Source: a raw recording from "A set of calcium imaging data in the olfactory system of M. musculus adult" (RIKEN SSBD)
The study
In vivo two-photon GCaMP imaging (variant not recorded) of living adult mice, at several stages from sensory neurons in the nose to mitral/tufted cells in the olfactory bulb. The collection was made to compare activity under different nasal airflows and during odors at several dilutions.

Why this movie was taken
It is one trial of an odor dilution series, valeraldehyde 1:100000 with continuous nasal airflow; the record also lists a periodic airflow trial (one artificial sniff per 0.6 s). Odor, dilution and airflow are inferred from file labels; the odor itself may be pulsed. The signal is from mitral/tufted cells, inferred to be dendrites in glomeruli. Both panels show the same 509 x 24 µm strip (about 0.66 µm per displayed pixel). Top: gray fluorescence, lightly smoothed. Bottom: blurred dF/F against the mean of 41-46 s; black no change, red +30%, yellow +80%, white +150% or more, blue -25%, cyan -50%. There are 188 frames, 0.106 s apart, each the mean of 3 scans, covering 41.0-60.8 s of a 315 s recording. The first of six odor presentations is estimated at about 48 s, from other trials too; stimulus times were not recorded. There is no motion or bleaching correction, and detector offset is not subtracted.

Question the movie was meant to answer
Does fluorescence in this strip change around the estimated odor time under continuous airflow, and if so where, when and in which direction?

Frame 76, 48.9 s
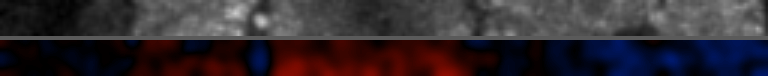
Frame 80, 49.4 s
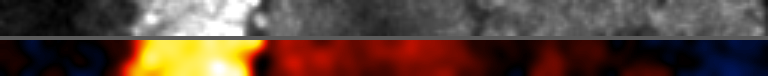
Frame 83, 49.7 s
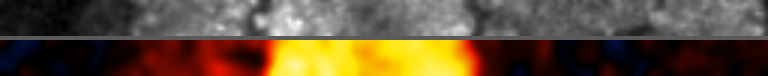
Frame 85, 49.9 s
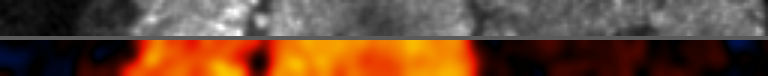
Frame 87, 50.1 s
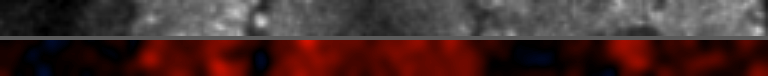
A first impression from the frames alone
Two bursts about 0.6 s apart under supposedly continuous airflow. The wider unit jumps at 49.0 s, returns close to baseline at 49.5 s and jumps again across its full width at 49.7 s. The interval matches the artificial sniff period listed for the other airflow trial, yet neither unit shows such a rhythm before or after the response. Inference: a circuit-generated rebound, pulsed odor or residual pressure cycling could set it. If it is intrinsic, the bulb would recreate a sniff-like interval without sniffs.

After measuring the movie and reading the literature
Smell evokes double burst under steady airflow
In one of two responding patches of a mouse olfactory bulb, fluorescence flashed twice about 0.63 seconds apart around the estimated odor time in steady airflow, and did nearly the same in sniff-like airflow, but with one presentation each the cause of the interval is untested.

The tests that would decide the cause could not be run: no odor, pressure or breathing trace, no receptor-axon imaging of these glomeruli, and no other presentation is available. What can be said is what was seen, in one strip, at one presentation per airflow.

The double burst is real in 1 of 2 strongly responding compartments. In the wide, glomerulus-like unit, fluorescence rises at 48.98 s, falls almost to baseline, and rises again at 49.61 s to 1.86 dF/F, about 44 baseline standard deviations. Both bursts fill the same area and their maps correlate at 0.93. The narrow unit instead shows one very large event, a smaller later bump (0.77), a dip and a slow wave. 'Both compartments' is therefore too strong.

The processing is unlikely to have made this. Each frame averages 3 scans, which blurs timing to about 0.1 s but cannot create a 0.63 s gap; the gray panel used is only lightly smoothed and gamma-corrected, and the wide unit is not clipped. Excerpting matters more: the window shows one of six presentations, so reliability is unknown.

In the partner trial with periodic airflow the wide unit oscillates at 0.60 s with amplitude 0.19-0.20. In the continuous trial the same fit gives 0.014 before and 0.005 after; two of four fitted values, one per unit, are borderline above other frequencies. Yet the wide unit bursts twice in both trials, 0.63 s apart in continuous and 0.65-0.68 s in periodic airflow. Neither equals the sniff period exactly, though the sampling is coarse.

I infer a unit-specific odor response of excitation, fast shut-off and re-excitation, at about 45%. Several measurements count against it. The narrow unit bumps near the second burst. In the periodic trial 2 of 9 right-hand bins carry a weak two-pulse signal (z 2.4 and 3.0), against 0 of 9 in the continuous trial, which a shared odor pulse or spread of light could give. There the bursts also begin soon after successive airflow troughs. Unsteady odor delivery is the main rival.

That the bulb recreates a sniff interval is not supported: there is one interval, no third sharp burst and no sustained rhythm.

The nearest paper I opened, PMC6597857, reports multiphasic M/T responses with artificial inhalation; PMC3027679 finds no slow rhythm in continuous clean airflow in rats. What is left as new is two full bursts under continuous airflow, once. The probable source, Iwata et al. 2017, could not be opened and may plot this trial.

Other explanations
1. Unsteady odor delivery (valve or plume giving two pulses, same hardware in both trials), about 30%. For: similar intervals; odor may be pulsed; narrow-unit bump; weak two-pulse signal in 2 of 9 right-hand bins of the periodic trial. Against: narrow unit nearly lacks the second bump in the periodic trial, though inhibition could hide it; 0 of 9 such bins in the continuous trial.
2. Receptor neurons fire twice (adaptation and recovery), about 13%. Not testable here: no axon imaging of this strip.
3. Residual cyclic pressure or airflow in the continuous trial, about 8%. For: interval near 0.60 s; two of four fits borderline. Against: wide unit at most 7% of the periodic amplitude before and 3% after (narrow about 3% and 15%). A flow change confined to odor delivery is not excluded.
4. Intrinsic pacemaker recreating a sniff interval, about 3%. Against: no third sharp burst, only a plateau of 0.3-0.4 to about 50.9 s; interval not exactly 0.60 s.
5. Motion, clipping, splicing or display artefact, under 1%.

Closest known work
Nearest opened: PMC6597857 (Short and Wachowiak 2019; passages), two-photon calcium imaging of M/T cells with artificial inhalation; responses could include multiphasic excitatory components, rare or absent in OSNs. Same: multiphasic M/T odor response. Left as new, in what I read: two full-size bursts at one odor onset in continuous airflow, seen once.
PMC8059884 (passages opened): glutamate input to M/T dendrites has slow dynamics including biphasic patterns that may arise in OSNs; supports an input rival.
PMC3027679 (Courtiol 2011; passages opened): rat bulb, continuous clean nasal airflow gave no slow LFP rhythm; agrees with the flat baseline. Odor in continuous flow not tested in passages read.
PMC3432043 (passages opened): cites earlier work that slow patterning was not observed during continuous odor stimulation; about sustained patterning.
PMC13330860 (passages opened): human bulb theta initiated by a sniff; distant analogy.
PMC7378796 (passages opened): sniff-locking; GCaMP6f decay about 150 ms, compatible with the decay here.
PMC5179112 (passages opened): respiration gates mitral input; no double burst in passages read.
Iwata et al. 2017: probable source, not opened.

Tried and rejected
Motion, clipping, duplicate frames and global brightness change: rejected for the wide unit. Two sub-areas each firing once: rejected, same pixels and r = 0.93. Ongoing 0.6 s rhythm in the continuous trial: no clear rhythm, two of four fits borderline, strong in the positive control. Equal double burst in both units: rejected. Shared two-pulse signal elsewhere: 0 of 9 right-hand bins in the continuous trial, 2 of 9 weakly in the periodic trial, so not fully rejected. Subtracting the fitted airflow wave left the periodic trial's second burst (residual 1.95), which does not exclude nonlinear sniff-locking.

